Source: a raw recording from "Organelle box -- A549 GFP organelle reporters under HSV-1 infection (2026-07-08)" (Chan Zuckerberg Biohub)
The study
Live human lung adenocarcinoma cells (A549), each well carrying one GFP-tagged organelle marker, were left uninfected or infected with mCherry-tagged herpes simplex virus 1 (HSV-1) at MOI 3 and imaged on a spinning-disk confocal. With this marker there are 18 uninfected fields (wells A4, D4) and 32 infected fields (wells B4, C4).

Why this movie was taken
It is one uninfected control field, well D4, for comparison with infected fields; it was not chosen for what it shows. Four panels show the same field. Top left: GFP-PEX3, a peroxisome marker, as a maximum projection that may not span the whole cell depth. Top right: label-free phase, one plane, reconstructed from brightfield. Bottom left: the viral mCherry channel, one plane; no virus was added here. Bottom right: Hoechst (DNA), one plane. Seven frames, at 0, 3, 6, 9, 12, 15 and 18 h, timed from virus addition to the infected wells. 0.351 µm per pixel. Fluorescence has fixed contrast and gamma 0.7; the brightest parts can saturate. Bleaching, drift and focus are uncorrected, and cells can move, divide or detach unseen between frames. Fields of one well may overlap and are not independent replicates.

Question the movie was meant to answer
Without virus, what happens, if anything, to the peroxisome signal, nuclei and cell layer over 18 h?

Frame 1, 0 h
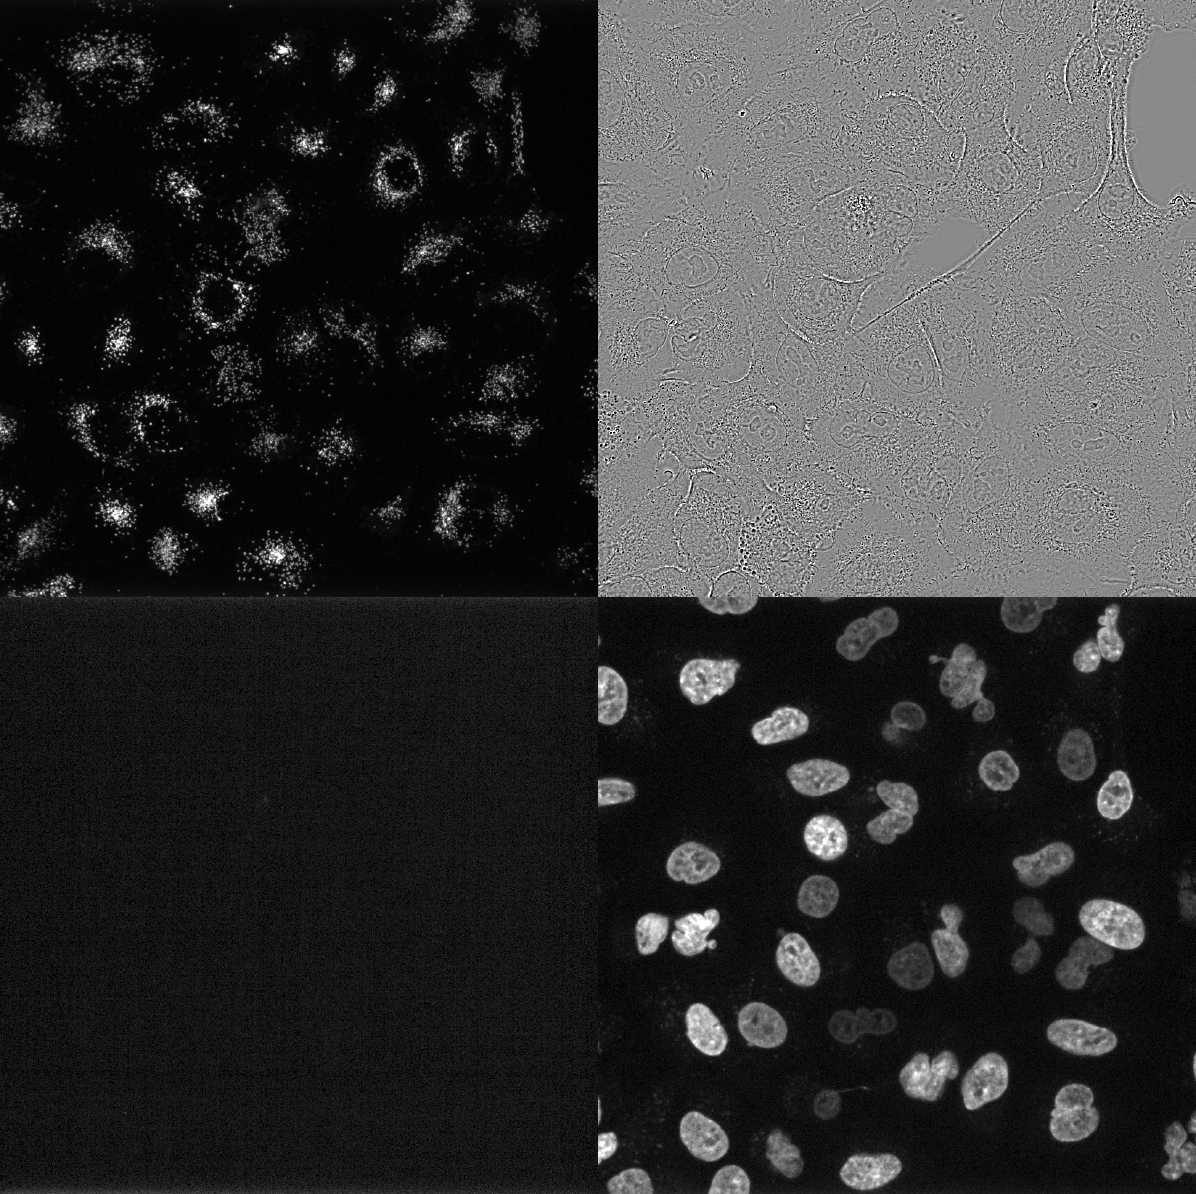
These are A549 lung epithelial cells in a nearly continuous sheet, and the GFP reports PEX3, a peroxisomal membrane protein that, from other work, is the membrane receptor for PEX19, the chaperone that delivers other membrane proteins (PMC10995880), and so helps build peroxisomes. Peroxisomes break down very-long-chain fatty acids, handle hydrogen peroxide, make ether-lipid precursors and carry the antiviral adaptor MAVS, whose peroxisomal signalling HSV-1 can dampen (PMC5320731), which is why their response is of interest. This well received no virus, so it tests what the cells do on their own over 18 h.

At the start, the peroxisomes are discrete puncta concentrated around or beside the nuclei. Some cells hold them in a compact juxtanuclear cluster, others spread them in a ring or loose cloud, probably reflecting differences in microtubule-based positioning and cell spreading. The sheet is flat and mostly closed, with nucleoli visible in phase, but two cell-free gaps remain, one bordered by a long, straight cell edge that may be under tension. The mCherry channel is at background except for one very faint speck over coarse granules, probably autofluorescence.

The nuclei are not uniformly normal: many are smooth ovals, but others are lobed, budded or fragmented. One small nucleus, with its own peroxisome cluster, sends a thin DNA thread toward a lobed neighbour, like a chromatin bridge left by incomplete segregation. Past missegregation could explain the other shapes too, as could stress from labelling or culture; either way, they predate the movie and cannot be viral.

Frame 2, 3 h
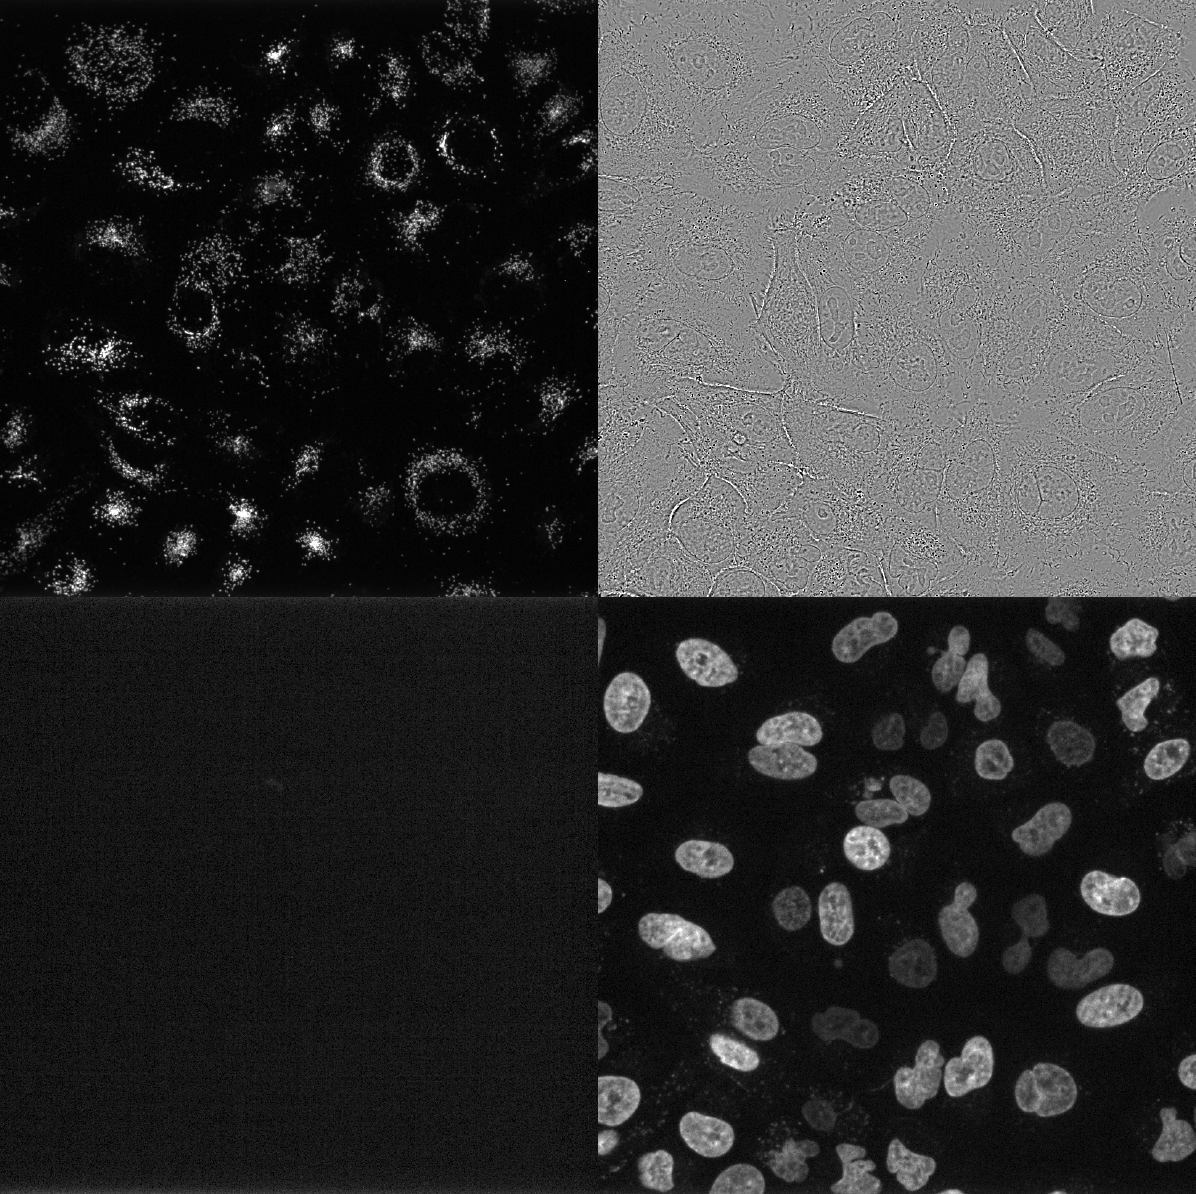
The uninfected sheet has closed its two gaps. Cells have spread and migrated into the open space, nuclei now lie where the larger gap was, and the long free edge is gone. No mitotic figure is caught, so movement and spreading probably did most of this, although a division between frames could be missed. The ridges now visible in phase are probably cell margins pressing together or overlapping.

Peroxisomes remain separate puncta but are redistributed within cells. One cell near the lower right, with a cleft nucleus, has changed from a lopsided cluster to a nearly complete perinuclear ring, probably through microtubule-based transport as the cell reshaped.

Nuclear irregularity has more than one origin. The pointed nucleus near the upper left is now a smooth oval, suggesting mechanical deformation or a change in viewing plane. The DNA thread at the lower centre now leaves the lobed nucleus and almost reaches the small one, so it is probably a chromatin bridge between incompletely separated sisters. On the left, two nuclei with separate peroxisome clusters have given way to one large nucleus under a single cloud, perhaps two nuclei pressed together after cell fusion or overlap. The mCherry channel stays at background apart from a faint smudge beside DNA-positive fragments, probably autofluorescent debris.

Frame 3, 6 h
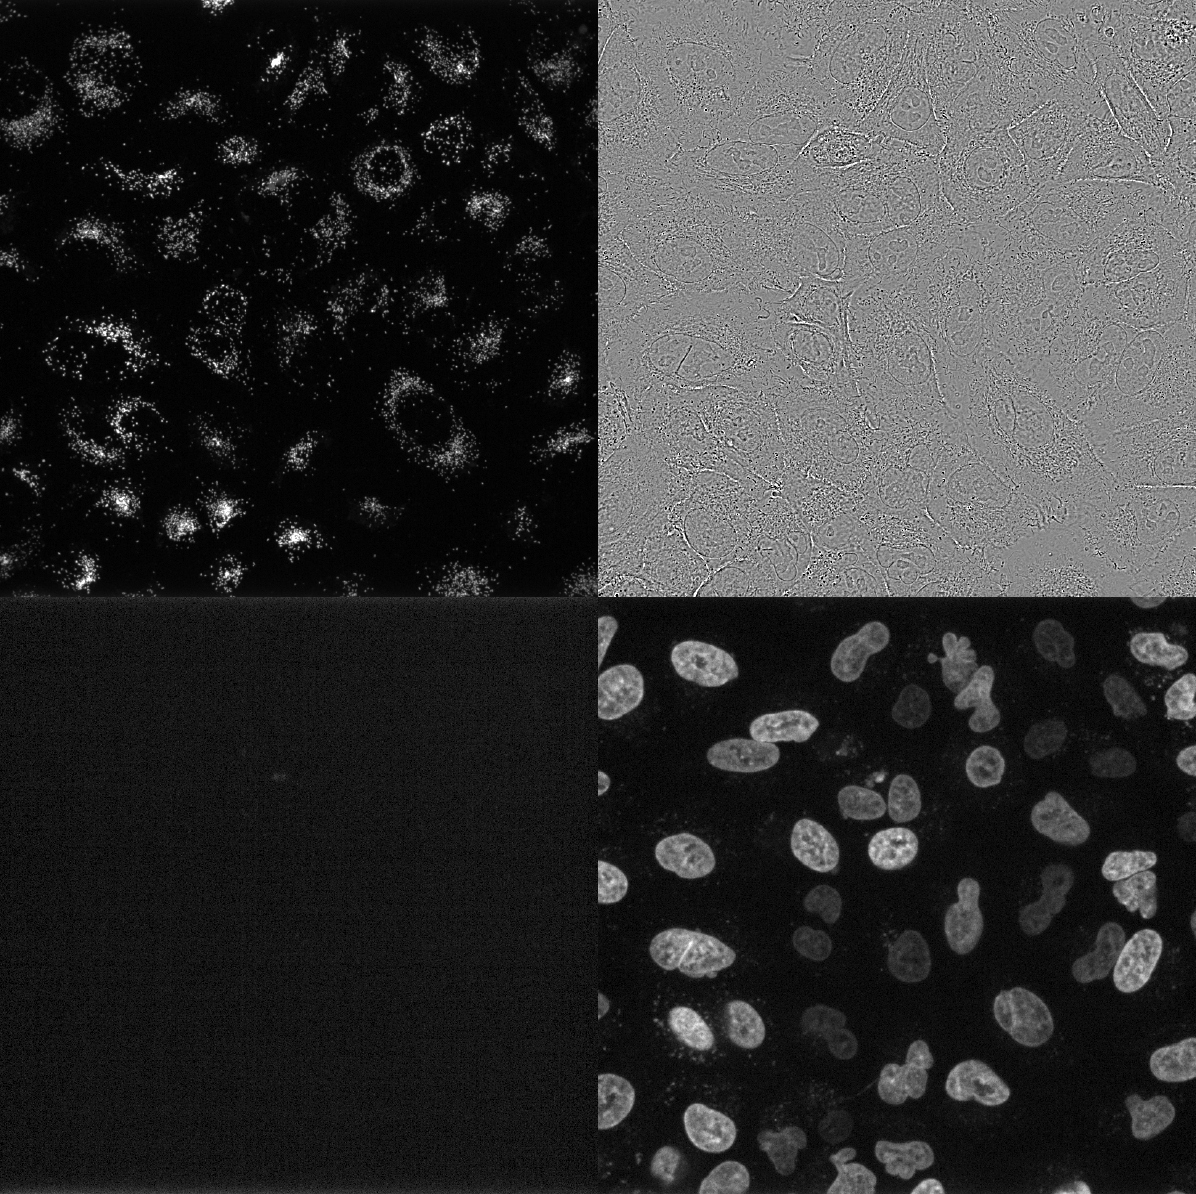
The uninfected cells have probably kept dividing, unseen between frames. Left of centre, one dim nucleus inside a ring of peroxisomes has been replaced by two smaller ones, each with its own puncta and about half the parent's Hoechst signal, as expected if daughters share both DNA and peroxisomes. A dim pair in the upper right and a bright, closely apposed pair on the right are probably further daughters, although neighbours have moved and no chromosome plate is visible. Near the top, one cell has drawn in to a sharply outlined, granular mass with only faint Hoechst and a tight ring of PEX3; it could be rounding for mitosis, retracting or dying.

Not every pair is new. Above centre, the two lobes of a bent nucleus have moved apart into two nuclei that still share one peroxisome cluster, so this cell is probably binucleate. The DNA fragments and mCherry smudge lie within that cluster, supporting debris, perhaps engulfed.

Other nuclei also change shape. One budded nucleus near the top now has several lobes, while a dumbbell's thin neck has widened. Cytoskeletal forces on a weak nuclear envelope could do this, as could a shift in viewing plane.

The cell with the cleft nucleus has elongated, stretching its peroxisome ring and gathering puncta toward one end. A smooth patch at the lower right is probably a thin lamella, since it keeps more texture than bare substrate.

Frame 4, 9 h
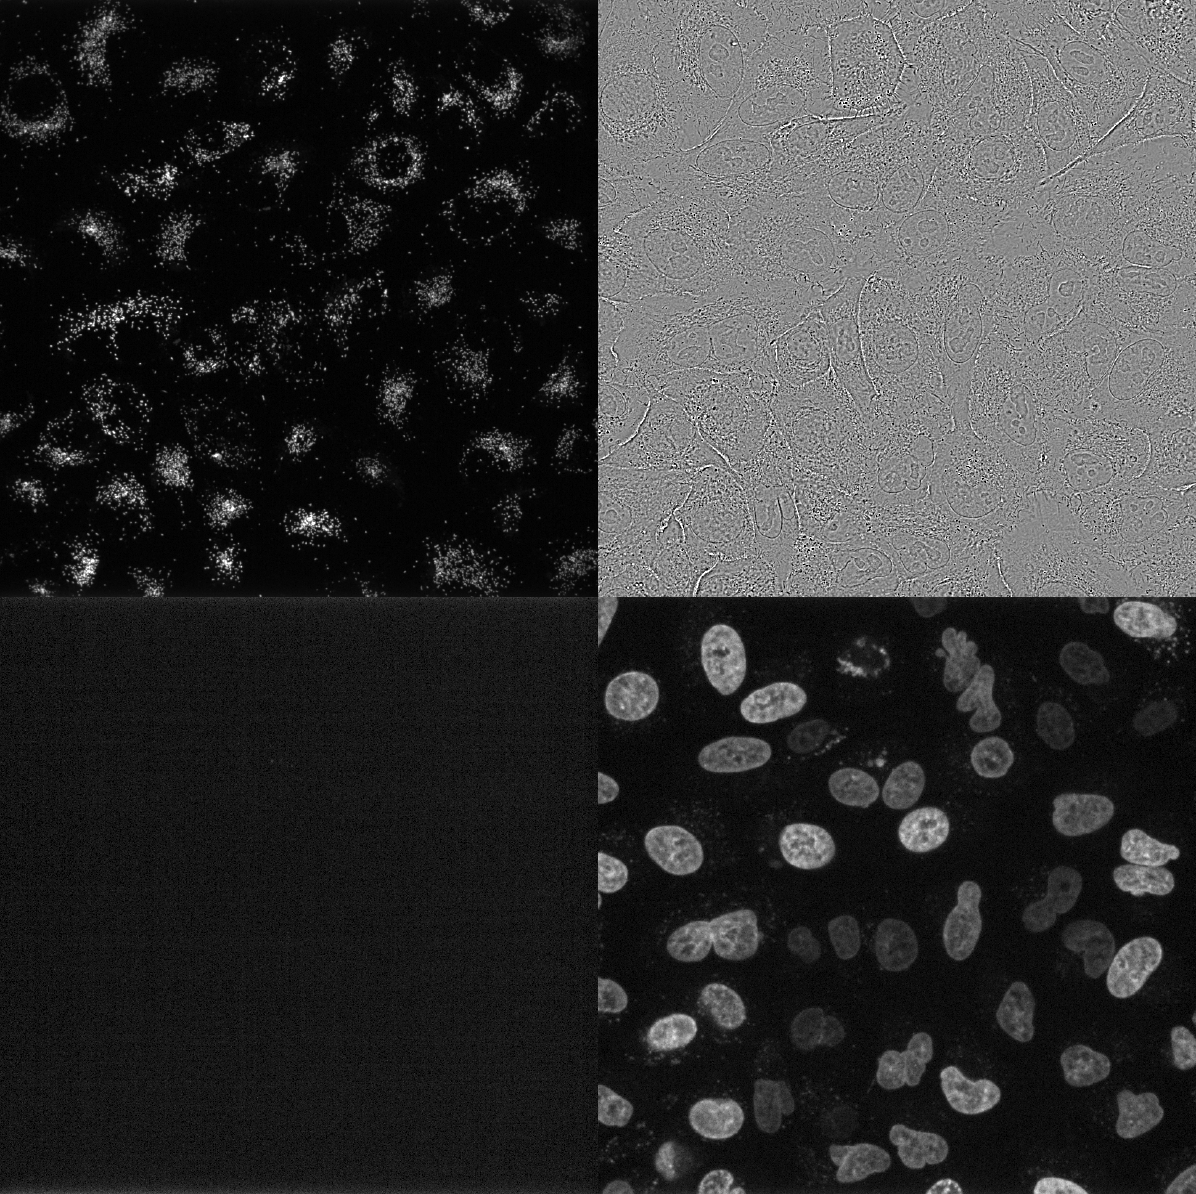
The uninfected sheet is still proliferating. The cell whose peroxisome ring was stretched at 6 h has probably divided: its large cleft nucleus is replaced by two smaller ones, each with its own compact peroxisome cluster, as if the puncta were shared out between daughters. Its elongation and the cleft in its nucleus did not prevent this.

Near the top, a dumbbell nucleus has given way to a broken ring of bright chromatin in a granular, sharply outlined cell. This could be a prometaphase ring around a spindle, but dying chromatin or Hoechst-positive granules around an out-of-plane nucleus would look similar; its fate should decide.

On the left, a grooved nucleus has opened into two touching lobes under one continuous arc of peroxisomes. This suggests a bilobed or binucleate cell rather than new daughters.

Peroxisomes elsewhere remain separate puncta. The mCherry smudge has almost vanished while nearby DNA fragments persist, so it never behaved like spreading infection.

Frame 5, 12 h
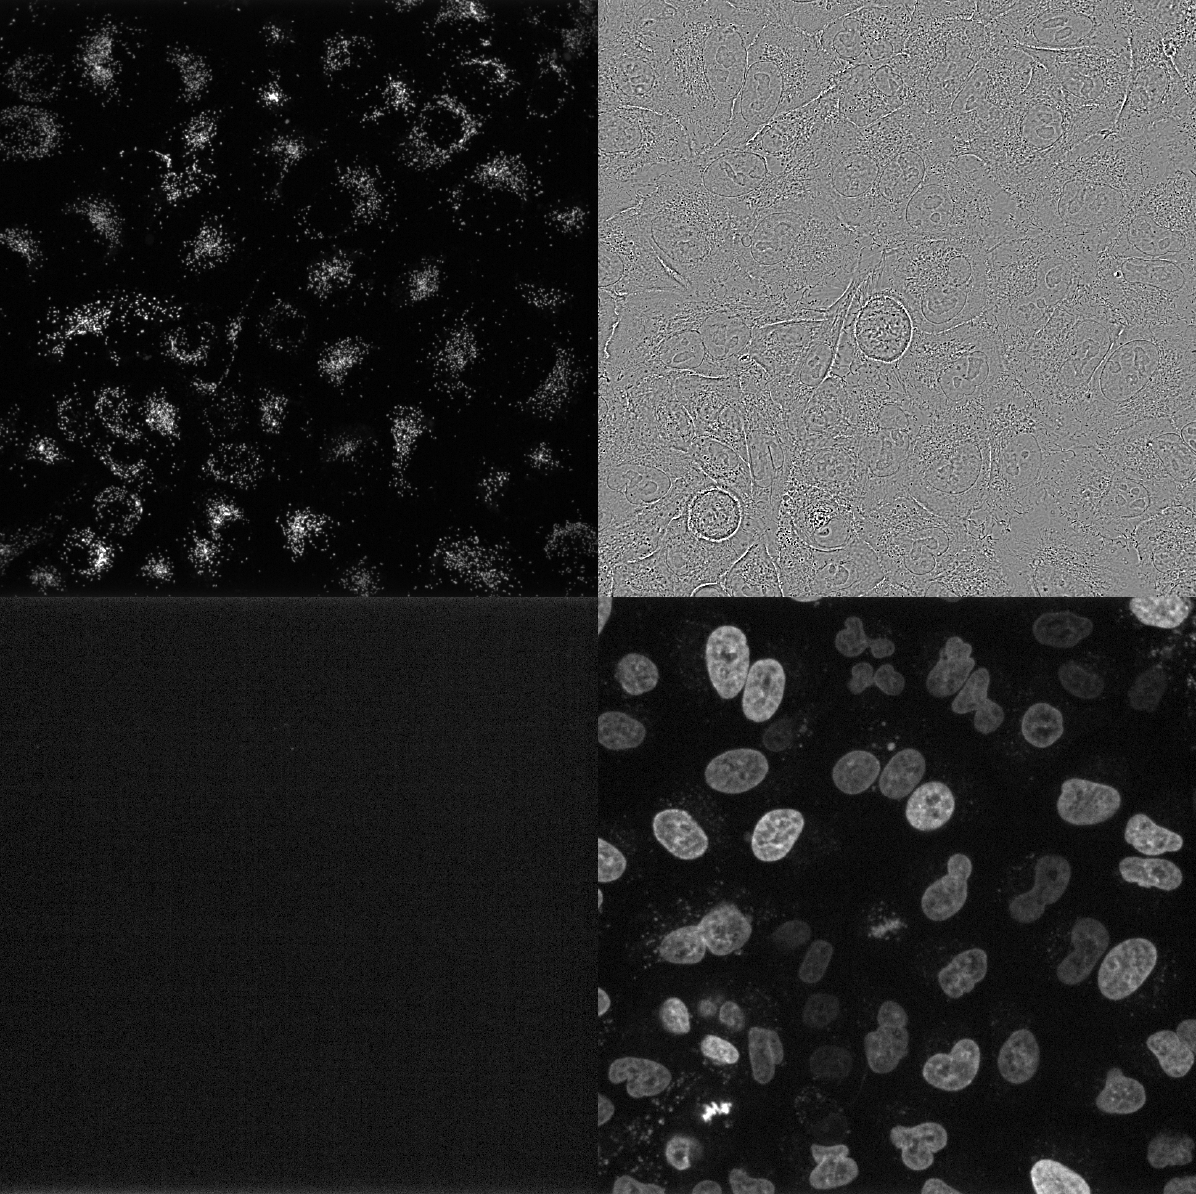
The uninfected sheet is now caught dividing. Two cells, one near the centre and one at the lower left, have rounded up inside sharp circular margins in phase, and their interphase nuclei have given way to condensed chromatin: a short, dim plate resembling metaphase and an irregular bright mass in prometaphase or metaphase. Their peroxisomes remain separate puncta around the chromatin, divided almost evenly between its two sides (about 20 to 17 in the central cell, 32 to 28 in the other), which would help share them between daughters. In HEK293 and HeLa cells peroxisomes cluster at the spindle poles in metaphase (PMC2633614); tight polar clusters are not evident here.

Near the top, the broken chromatin ring at 9 h has been replaced by two lobed nuclei with similar Hoechst signal, each near its own peroxisome cluster. This favours prometaphase over death. The lobes probably reflect uneven envelope reassembly or lagging chromosomes rather than a gross loss of DNA by one daughter. Four small nuclei at the lower left could be further daughters, but their parentage is uncertain.

The left bilobed nucleus stays joined, supporting a stable abnormality. mCherry remains at background except for a pinpoint on the last bright DNA fragment above centre.

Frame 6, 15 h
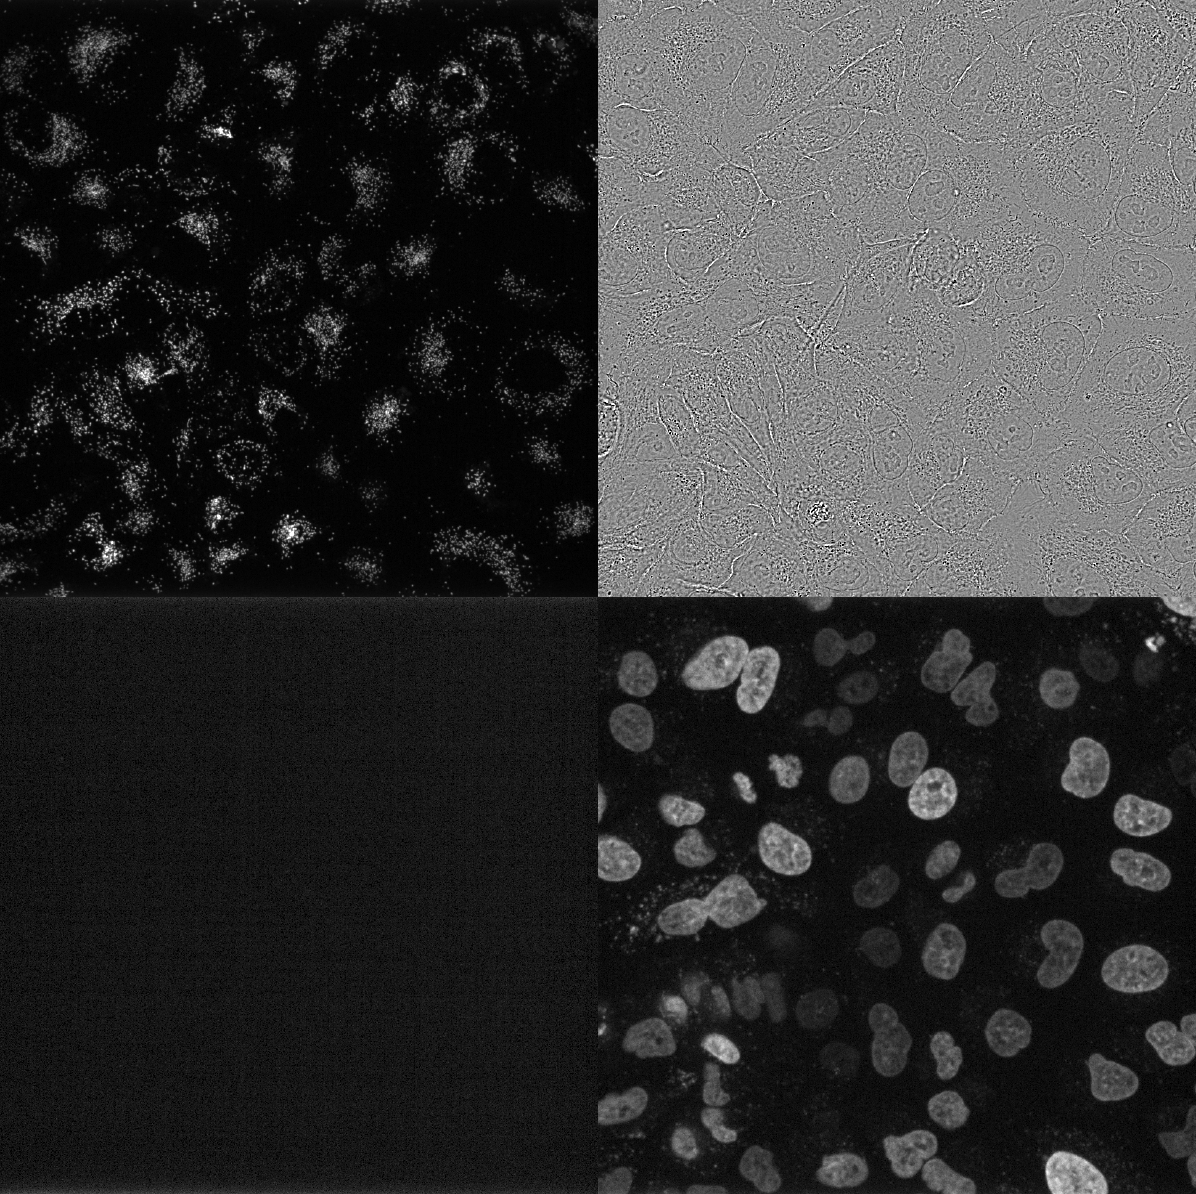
The uninfected cells have completed the divisions begun at 12 h and started more. The central metaphase cell has flattened into two probable daughters, each with a dim, rounded nucleus inside a loose ring of PEX3 puncta, so dispersed peroxisomes evidently reached both sides. The bright mitotic mass at the lower left has given way to two small nuclei, probably its daughters.

Between frames, one oval nucleus at the upper left became two compact, ragged chromatin masses, as in late telophase, their unequal size reflecting uneven segregation or viewing angle. The oval below it was also replaced by two small nuclei. Right of centre, a budded nucleus has yielded two nuclei in adjoining rounded cells, and below centre a bright kidney-shaped nucleus has become two of nearly equal size and DNA signal on either side of a cell border, so budding and indentation did not block division. A rounded cell with bright chromatin, cut off at the left edge, is probably also in mitosis.

At the lower left, slender nuclei lie parallel to ridged cell borders, probably squeezed as the sheet crowds. Near the top, lobed nuclei persist after division, and the left bilobed nucleus remains joined. Hoechst-positive granules now crowd the cytoplasm around it. The bright DNA fragments above centre and their mCherry speck are gone, cleared or out of plane. Peroxisomes are still mostly separate puncta.

